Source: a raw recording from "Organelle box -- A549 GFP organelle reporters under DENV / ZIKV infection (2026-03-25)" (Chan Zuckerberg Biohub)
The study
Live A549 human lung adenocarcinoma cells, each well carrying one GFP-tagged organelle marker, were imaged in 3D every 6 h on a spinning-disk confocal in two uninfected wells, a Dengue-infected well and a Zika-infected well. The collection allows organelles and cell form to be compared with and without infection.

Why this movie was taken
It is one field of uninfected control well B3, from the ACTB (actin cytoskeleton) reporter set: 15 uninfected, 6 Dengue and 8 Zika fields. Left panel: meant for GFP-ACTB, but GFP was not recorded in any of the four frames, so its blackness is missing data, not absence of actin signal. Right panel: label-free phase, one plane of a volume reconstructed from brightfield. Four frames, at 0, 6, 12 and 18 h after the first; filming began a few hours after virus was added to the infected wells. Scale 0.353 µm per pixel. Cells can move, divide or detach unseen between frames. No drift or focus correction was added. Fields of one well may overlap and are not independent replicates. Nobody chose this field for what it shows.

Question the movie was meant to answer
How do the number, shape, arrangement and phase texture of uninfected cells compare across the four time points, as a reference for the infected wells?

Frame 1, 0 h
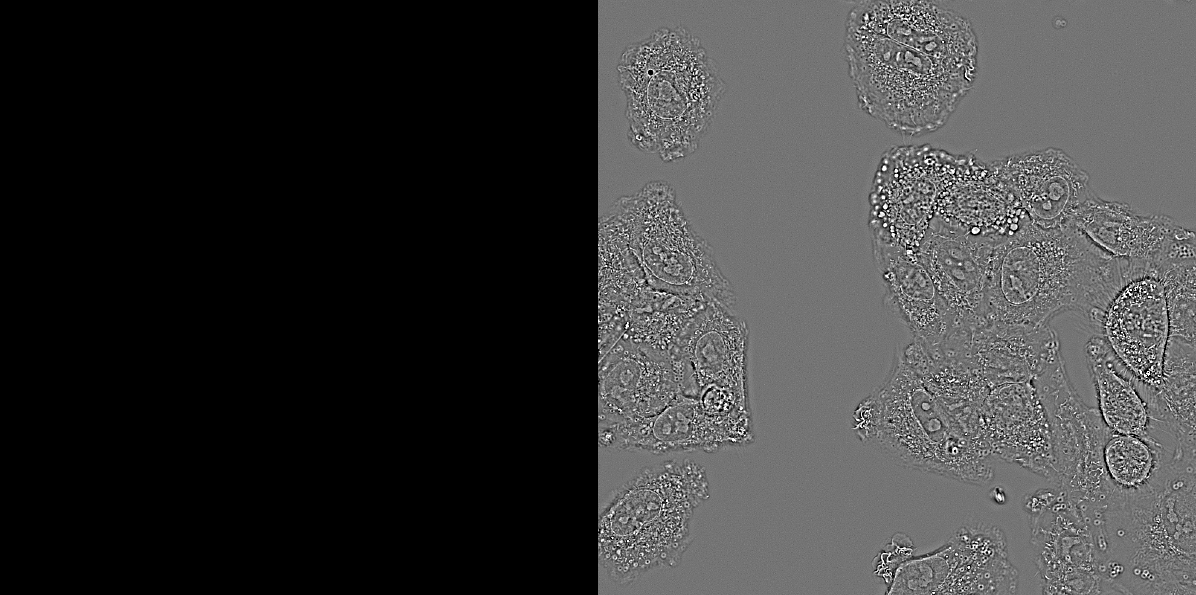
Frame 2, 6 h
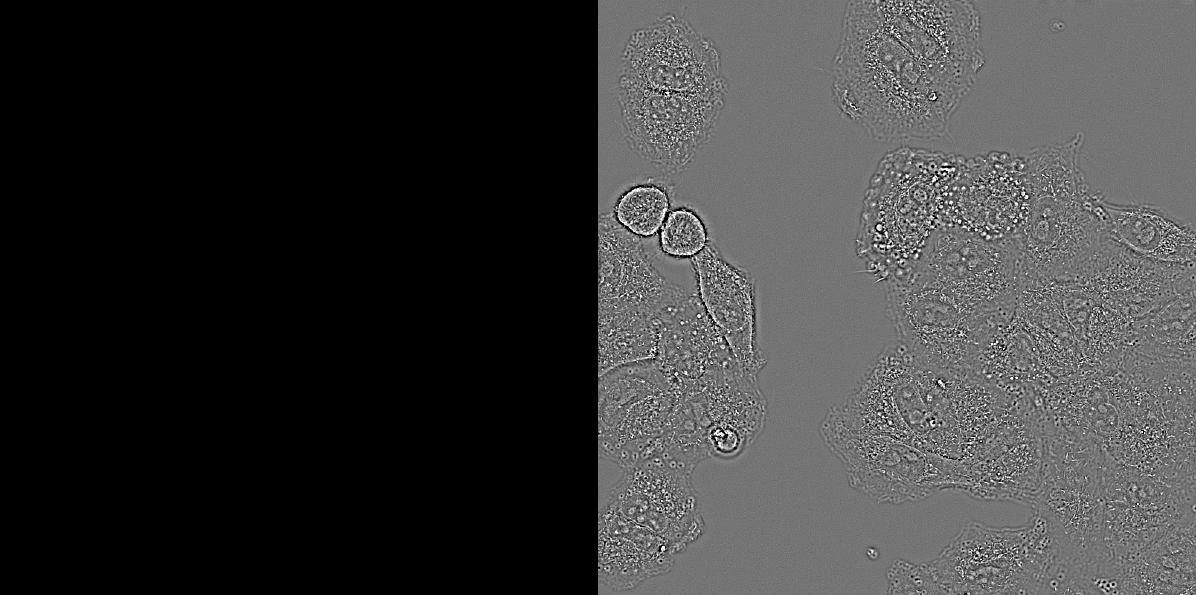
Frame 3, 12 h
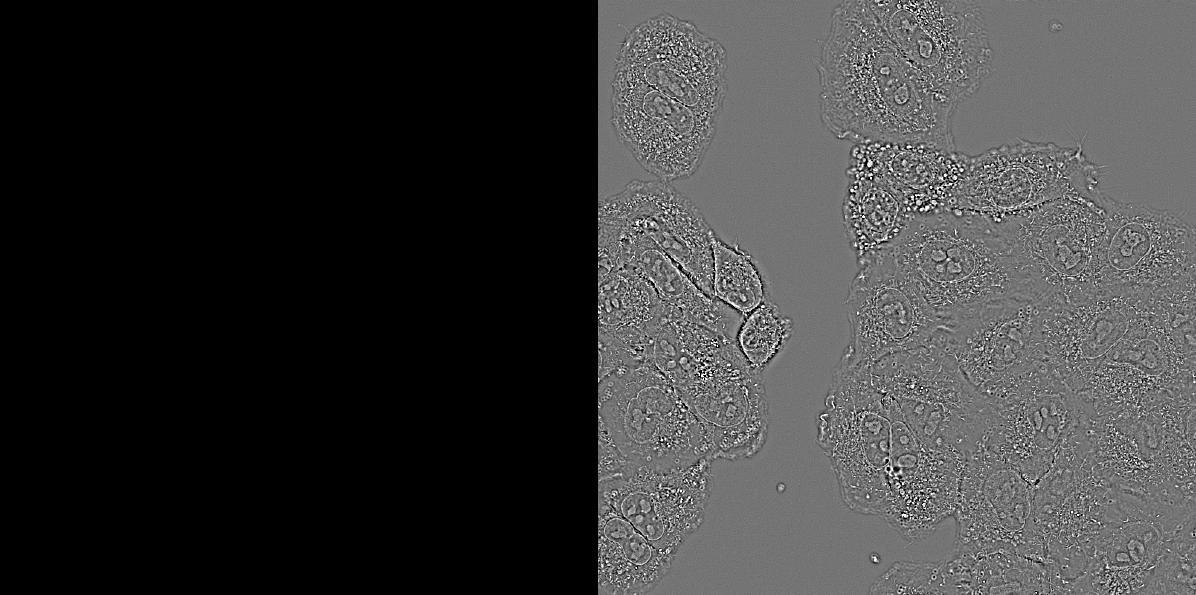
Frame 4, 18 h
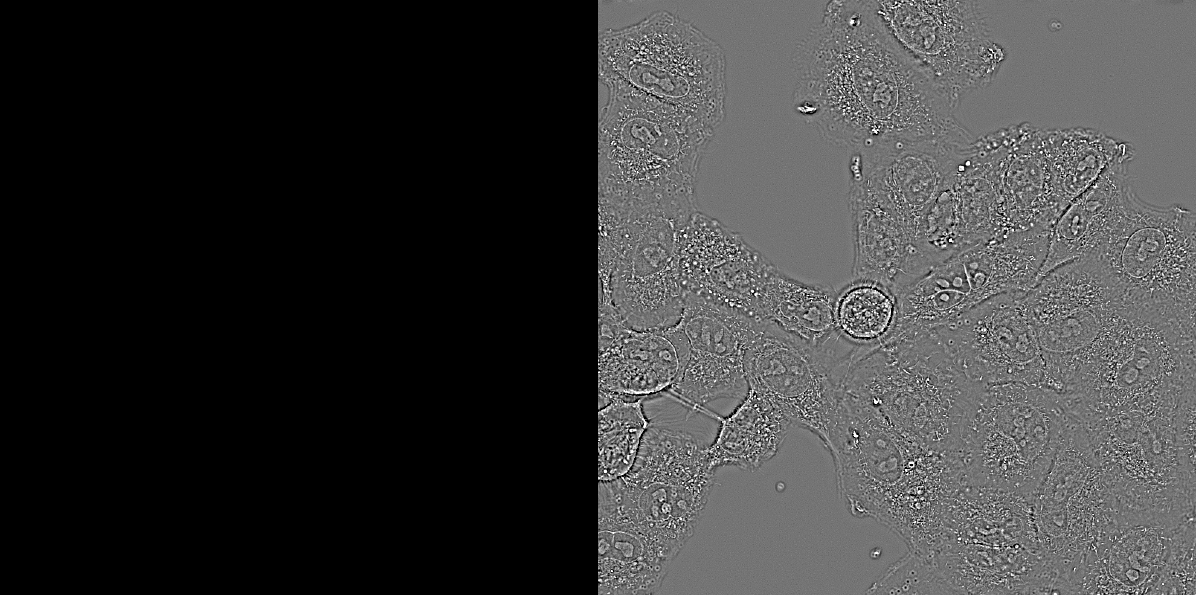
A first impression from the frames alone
Droplet-packed cells persist for 12 h, then none is recognisable within one 6 h interval. Frames show two neighbouring cells packed with large refractile droplets at 0 and 6 h, two packed cells plus a sparsely loaded one at 12 h, and flat droplet-poor cells with only marginal droplets at 18 h. Stable storage followed by rapid loss suggests a switch rather than slow consumption. Candidates are lipolysis or lipophagy, exocytosis of lamellar body-like stores, dilution by division, or departure of the hosts. The contents are probably neutral lipid or lamellar bodies, but no marker identifies them. This happens without virus, which matters because flaviviruses are known from other work to alter lipid droplets.

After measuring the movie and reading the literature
Crowded droplets thin out; cause not shown
In one small group of uninfected lung-cancer cells, visible droplets fell to about a third to a half within six hours without disappearing, but cells could not be followed and only one depth was shown, so a sudden loss of stored material is not demonstrated.

The z volumes and cell tracking that would decide this case were not available, and the local focus test that could be run did not show the flat cells to be out of focus (texture 11.0 against 12.5 in ordinary cells). The claim kept is therefore narrow: in 1 of 1 packed group in this movie, visible droplets fell markedly between 12 and 18 h but did not all disappear.

Two neighbouring A549 cells are packed with refractile droplets at 0 and 6 h; at 12 h there are two packed cells and a sparser one. The packed pair gives 62, 78 and 60 bright round blobs. At 18 h two flat cells on the site give 2, and the cells just to the right give 37. Ordinary cells also yield blobs, so I subtracted their rate. The excess then falls from 78.5 to 37.9, 61.3 to 18.5 or 23.0 to 7.4, depending on threshold, leaving 30-48 %. This counts against my first, milder reading. The cells to the right nevertheless remain richer than ordinary ones: 37 blobs where 13.2 are expected.

A drop in one plane need not be consumption. In uninfected1_2, one measured island has an excess of 54.9, 9.0, 55.4 and 43.9 over the four times: a sixfold fall that reverses. Its texture stayed high at the dip, so plain blur is not the answer there either; depth, movement, a change of cells at the field edge and refilling all remain open. In uninfected2_3 blobs fall from 91 to 4 as the frame visibly defocuses. In uninfected1_4 one rounded packed cell is followed by a flatter, poorer-looking cell, by eye. A lasting, tracked loss was seen in 0 of these 3 movies.

Showing one plane of each volume, every six hours, could have produced part of the fall; drift and whole-frame defocus alone could not. I put movement and spreading, with some droplets out of plane, at about 55 %, true rapid loss at about 20 %, division at 13 % and departure at 12 %. The strongest point against my choice is that the flat pair occupies nearly the packed pair's place and has no other known source.

No paper accompanies the record. Focus-dependent droplet appearance in phase images (PMC12914761) and droplet change through the cell cycle (PMC6469922) are published. What is new is one untracked local case. The archive's z volumes at 12 and 18 h are the next test.

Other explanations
1. Rapid true loss in the same cells (lipolysis, lipophagy, secretion): about 20 %. For: background-corrected fall of 52-70 %, flat pair at ordinary level on the old site, no strong blur. Against: enriched cells remain alongside; no identity; no marker.
2. Dilution mainly by division: about 13 %. For: about three nuclei on the strip at 12 h, five or six at 18 h (by eye); a round granular cell nearby. Against: no division seen; halving would not give two near-ordinary cells.
3. Departure or detachment of a packed cell: about 12 %. For: the six-hour gaps; a round cell at x 865, y 310 (10 blobs). Against: a 12 h neighbour at that spot can account for it.
4. Whole-frame defocus or drift alone: rejected.
These percentages are judgements. Neutral lipid, lamellar body and other vesicles cannot be told apart without a marker.

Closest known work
Nearest opened: PMC12914761, label-free phase imaging of droplets in oleate-fed HeLa cells; ring-like droplets change appearance with focal position. Same: label-free droplets, focus dependence. Differs: cell line, oleate, dye check, another phase method, fast imaging.
PMC6469922 (opened): droplet number and position vary through the cell cycle in NIH 3T3. Same: change without virus. Differs: synchronised, stained populations.
PMC13116223 (opened, passages): static culture for up to 25 days alters A549 lipid metabolism; no hourly single-cell droplet series in the passages read.
PMC12829991 (opened, passages): uneven partition at division in colon cancer cells, by cytoplasmic dye, not droplets.
PMC5085087 (abstract only): long A549 culture promotes multilamellar bodies.
PMC2663816 (abstract only): variable droplet content among 3T3-L1 cells.
What is left as new: only one untracked local fall in visible droplets in uninfected A549 cells.

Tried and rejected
Whole-field blob counts (246, 202, 209, 218) mix droplets with mitochondria and nucleoli, so outlines with an ordinary-cell background replaced them. Large-blob counts gave 0-3 and were uninformative. My earlier claim that 44-72 % of the site's droplets remain was withdrawn: it lacked that background. My label of artefact was withdrawn too, as local blur was not shown. Matching cells by eye from 12 to 18 h gave two competing assignments. GFP was not recorded.

